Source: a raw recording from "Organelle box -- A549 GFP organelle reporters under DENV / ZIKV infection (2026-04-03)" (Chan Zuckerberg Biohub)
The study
Live A549 human lung adenocarcinoma cells, each well carrying one GFP-tagged organelle marker, were imaged in 3D every 6 h on a spinning-disk confocal, in two uninfected wells, one dengue-infected and one Zika-infected well. For this marker there are 14 uninfected, 9 dengue and 9 Zika fields.

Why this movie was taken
It is one uninfected control field (well B5), for comparison with infected wells; nobody picked it for what it shows. Left panel: GFP-tagged GOLGA2, a Golgi marker, as a maximum projection that may not span the cells' whole depth, reduced in size, gamma 0.7, fixed contrast; the brightest parts can saturate. Right panel: label-free phase of the same field, one plane, reconstructed from brightfield. Scale 0.352 µm per pixel. There are only 4 frames, at 0, 6, 12 and 18 h after the first; the archive says only that filming began a few hours after virus was added to the infected wells. No virus was added here. Cells can move, divide or detach unseen between frames. Bleaching, drift and focus are not corrected. Predicted nucleus and membrane channels are not shown. Fields of one well may overlap and are not independent replicates.

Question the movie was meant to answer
In uninfected cells, what do the GOLGA2 signal and the cells' appearance and number look like over 18 h, and does anything change?

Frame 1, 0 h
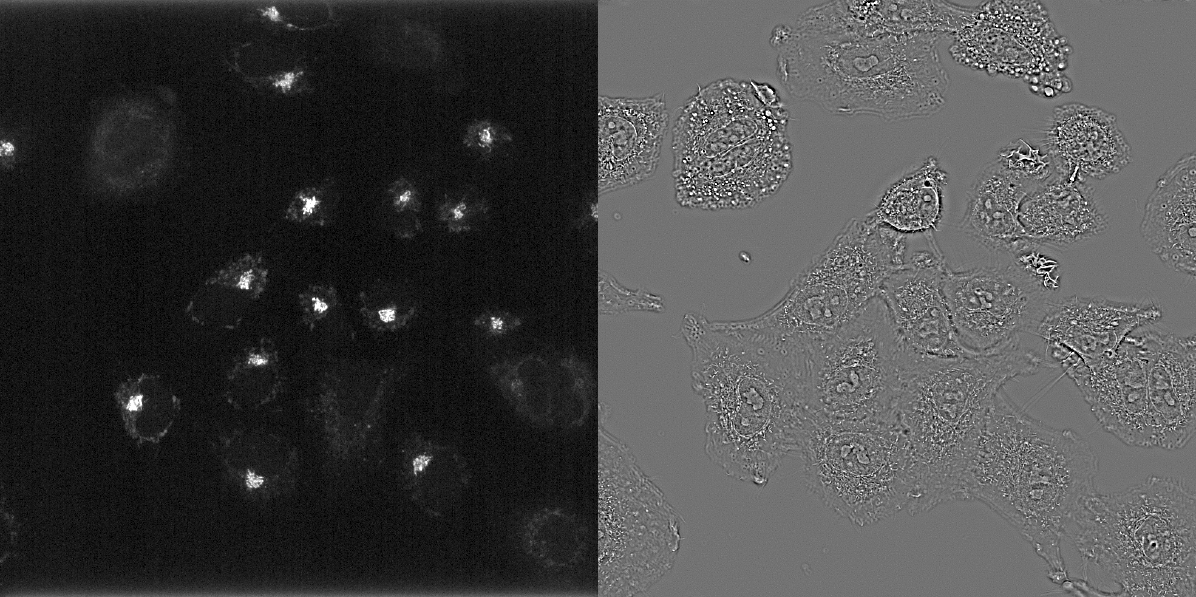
These are A549 lung adenocarcinoma cells growing as a loose epithelial island, with about a third of the field still open for spreading and division. GOLGA2 (GM130) is a matrix protein on the cis face of the Golgi, where it helps tether vesicles arriving from the ER and, in other work, helps link stacks into a ribbon. In interphase, dynein normally carries Golgi membranes along microtubules to the centrosome; in mitosis the ribbon is dismantled, then rebuilt. Dengue and Zika viruses bud into the ER and traffic through the Golgi, and in other cell types they expand the GM130-marked Golgi (PMC8648732), so this uninfected field shows how much Golgi shape and cell number vary without them.

At the start, most labelled cells hold one compact, juxtanuclear Golgi made of knotted, ribbon-like membranes, as expected for interphase. Weaker puncta and short segments curve around several nuclei; they may be outlying Golgi elements or ER-to-Golgi intermediates, though autofluorescence could contribute. A minority show only weak perinuclear or diffuse signal. Two such patches each enclose two nuclei pressed side by side, so they are sister-like pairs or binucleate cells that share the weak label. One of these pairs keeps a faint juxtanuclear cluster, which suggests low tag expression more than a dispersed Golgi. Two weakly labelled territories, one of them the other pair, are coarsely granular and blebbed, so those cells are stressed or not yet spread. Most other cells are flat with clear nucleoli, and I see no unambiguous mitosis.

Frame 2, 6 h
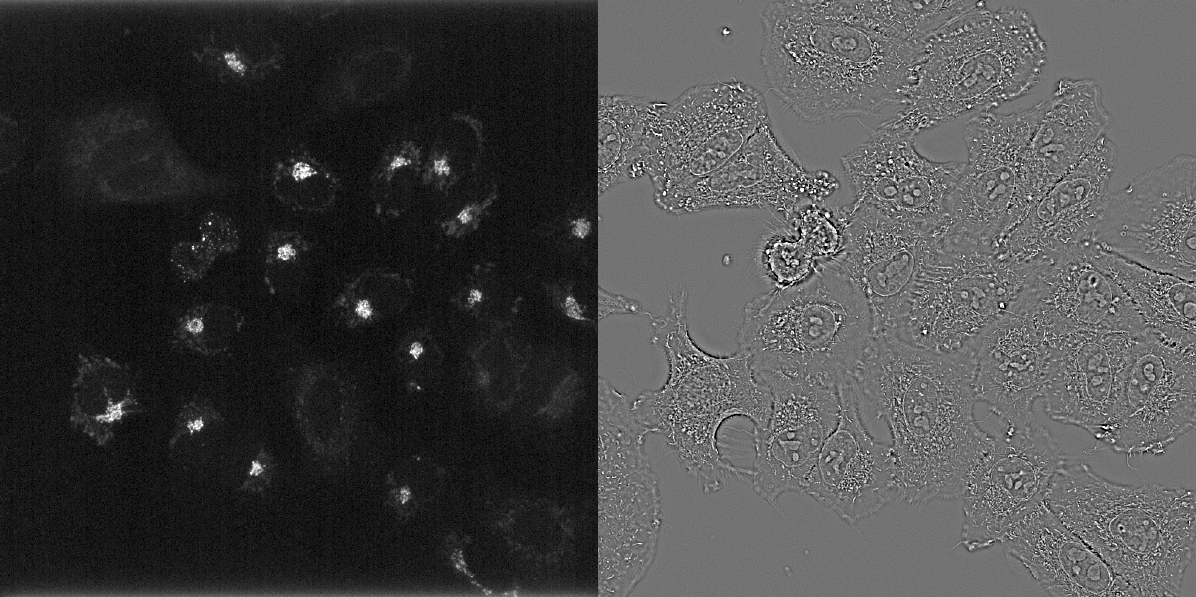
One cell is dividing, and its Golgi has been taken apart for the handover. Two rounded, highly refractile halves joined at a narrow waist mark late mitosis or cytokinesis. GOLGA2 in both is scattered into fine puncta, with no ribbon. In other work, CDK1 phosphorylation of GM130 favours importin-α binding, which shuts out the vesicle tether p115 and so helps the Golgi disperse (PMC6754406); the few brighter puncta near the waist may be early reassembly. This pattern is brief and normal, so it should not be counted as infection-like fragmentation.

A second cell may be approaching mitosis. Its Golgi was a compact knot at 0 h and now extends branches along the nucleus, while its nucleus, which had clear nucleoli, has turned evenly granular with none visible. In other work the ribbon is unlinked in G2, before mitosis begins (PMC9263219), so late G2 or prophase would fit; a thicker, partly unfocused cell could look similar. Other interphase cells keep compact Golgi, though one is ring-shaped, perhaps around the centrosome, and one near the lower edge is drawn out along its nucleus.

The island has spread from about 65% to 77% of the field: the small, clumped cells have flattened, and nuclei number about 28 rather than 24 by eye, through unseen division or cells moving in. The coarse, blebbed cells have flattened too, which favours incomplete spreading over lasting stress.

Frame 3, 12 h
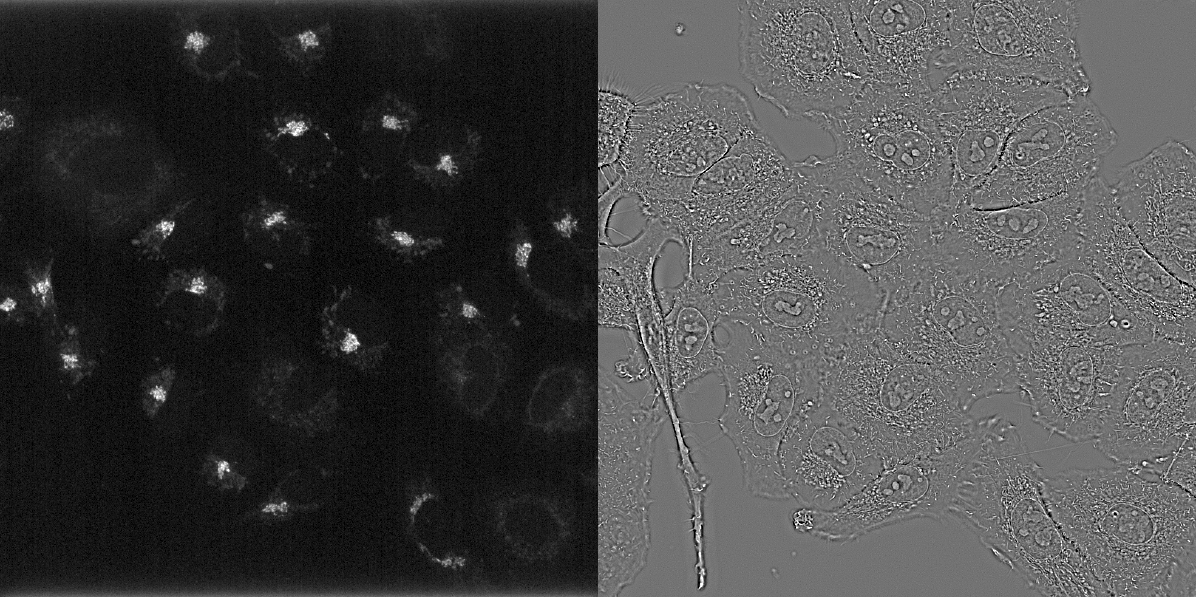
The division seen at 6 h has finished, and at least one daughter has probably rebuilt its Golgi. No rounded pair or field of scattered puncta remains; beside that site, a spread cell with an interphase nucleus holds a compact GOLGA2 ribbon. I cannot identify the second daughter with confidence. In other work, CDK1 inactivation and phosphatases let Golgi membranes fuse again, and dynein gathers them, within hours, so a 6 h gap could hide it all.

The cell with the branched Golgi and granular nucleus is no longer recognisable. Two labelled cells now lie at or near its site: a flat one with clear nucleoli and a compact Golgi, and a stretched, refractile one with a long process. They may be daughters of a division that fell between frames, or one may be that cell and the other an arrival. In the stretched cell the Golgi core stays compact, about 8 by 7 µm, with only fainter streaks drawn out along the cell.

Near the lower edge, the drawn-out Golgi now forms a crescent along about 40–45% of its nuclear outline. A cell cut by the field edge has pulled in its margin and left retraction fibres, so it is either retracting or rounding for mitosis. Most labelled cells stay compact, and several weakly labelled ones persist, which favours low tag expression over mitotic dispersal. Nuclear number shows no clear net change, with cells crossing the field edges.

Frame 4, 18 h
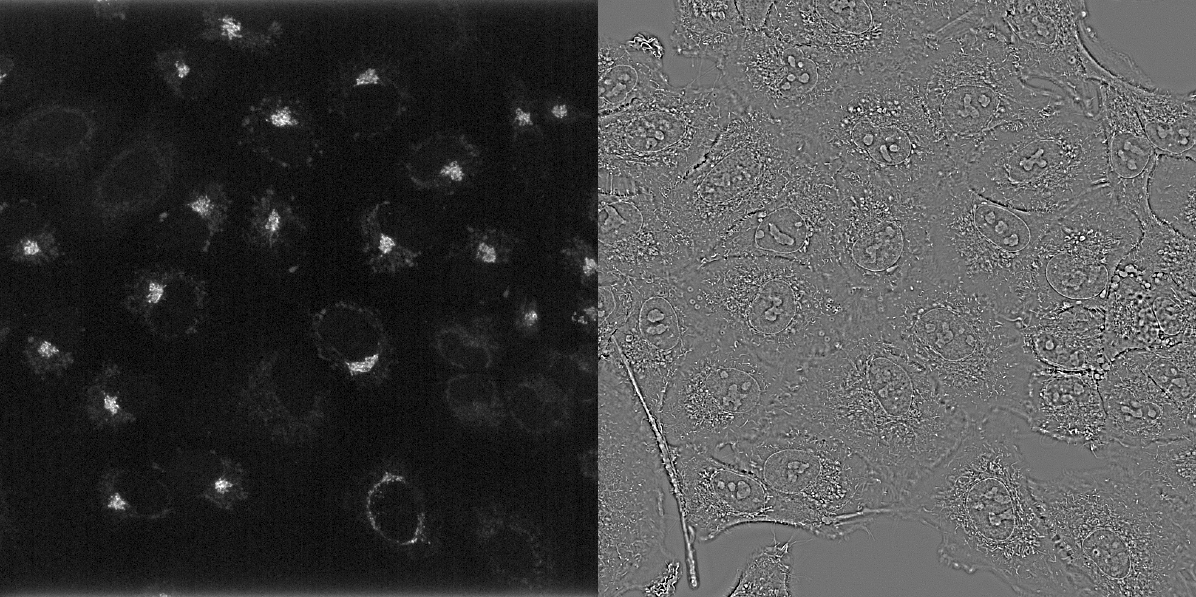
The island is becoming more confluent, now covering about 95% of the field, while its Golgi stay largely intact. Cells have filled most of the upper-left gap and nuclei have risen to about 33 by eye, through cells moving in and probably unseen division. Where one dim cell lay, two small, adjoining cells with refractile borders and smaller nuclei now both carry only weak perinuclear signal. They are probably its daughters; if so, low tag expression was inherited. The older weakly labelled pair, whose nuclei were pressed together in earlier frames, has parted from about 15 to 30 µm between nuclear centres, so these are two cells that share the weak label.

Golgi shape is changing in individual cells. Near the lower edge, the crescent has lengthened to line about 55–65% of the nuclear outline, leaving one side open. In a central cell, the compact Golgi has broadened into a bright plate about 12 µm long at one nuclear pole, with fainter elements around the rest. Neither cell is rounded, so mitotic dispersal is unlikely; changes in microtubule anchoring could remodel the ribbon this way.

Near the field edge, one cell has become coarsely vacuolated, with a compact Golgi and some separate bright pieces close by; it may be stressed. The stretched cell has moved off or flattened, leaving a thinner process that is probably a retracting tail. Across 18 h, uninfected cells divide, migrate and reshape Golgi, so an isolated unusual Golgi is not evidence of infection.

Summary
GOLGA2 marks the cis-Golgi, which interphase cells normally gather beside the nucleus using microtubules and dynein, and take apart for mitosis. At 0 h, most labelled A549 cells held one compact Golgi, while a few, including two side-by-side pairs of nuclei, carried only weak perinuclear or diffuse signal. By 6 h, clumped cells had flattened, and one rounded pair in late division had its GOLGA2 scattered into puncta. A second cell had a branched Golgi and a granular nucleus without visible nucleoli, possibly late G2 or prophase. By 12 h, no pair remained, and a spread cell beside that site held a compact Golgi. It is probably a daughter that had reassembled its ribbon, although the handover itself was not seen. Two labelled cells lay near the second cell's site, one of them stretched; by 18 h the stretched cell had moved off or flattened, leaving a process that is probably its tail. Cells closed most of the open space by 18 h, through spreading, movement and probably unseen divisions. Most Golgi stayed compact, but one lined more than half of its nucleus and another spread as a plate at one nuclear pole.

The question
The movie answers this partly. All four frames show that a compact juxtanuclear Golgi is the usual uninfected state, alongside a persistent minority of weakly labelled cells. Individual Golgi do vary: scattered in division or branched (6 h), crescent-shaped (from 6 h), and lining more than half of the nucleus (18 h). Cell cover rises from about 65% to 77%, 86% and 95% of the field. Compact Golgi rise from roughly 16 to 22 by eye, and nuclei from about 24 to 33, including cells cut by the field edges. That suggests growth, but migration across the edges prevents a division rate. The typical Golgi's integrated signal falls by about a quarter, most of it by 6 h. Two other uninfected fields fall by about 15–17%, so bleaching, focus or cell flattening are likelier than a change peculiar to this field. I see no population-wide Golgi dispersal and no intact cell caught dying, though one cell is vacuolated at 18 h. Six-hour gaps, one field and uncorrected focus and bleaching leave timing, lineage and intensity trends unsettled, and this movie contains no infected field.

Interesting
1. Interphase Golgi spreading around the nucleus. One cell's Golgi, drawn out along its nucleus at 6 h, lines about 40–45% of the nuclear outline at 12 h and 55–65% at 18 h. This could reflect altered microtubule anchoring, cell-cycle stage or early stress. The shape is clear and the identity probable; the cause is unknown. Filming every 10 min with centrosome, microtubule and cell-cycle markers would test this.

2. Possible inheritance of low GOLGA2 signal. Two small, adjoining dim cells at 18 h may descend from the dim cell there at 12 h, and another dim pair, pressed together at 0 h, parts by 18 h. Weak label thus runs in neighbouring pairs, suggesting stable differences in tag expression. Confidence is low to moderate because no division was seen. Lineage tracking, with anti-GM130 and anti-GFP staining, would separate low tagging from Golgi dispersal and autofluorescence.

3. A branched Golgi before a possible division. At 6 h one Golgi branches as its nucleus loses visible nucleoli, and by 12 h two labelled cells lie nearby, one of them stretched. This may be ribbon unlinking before mitosis (PMC9263219), but confidence is low because neither rounding nor separation was filmed, and a change of focus or a migrating neighbour could explain it. Filming every 5 min with a DNA marker would decide it.

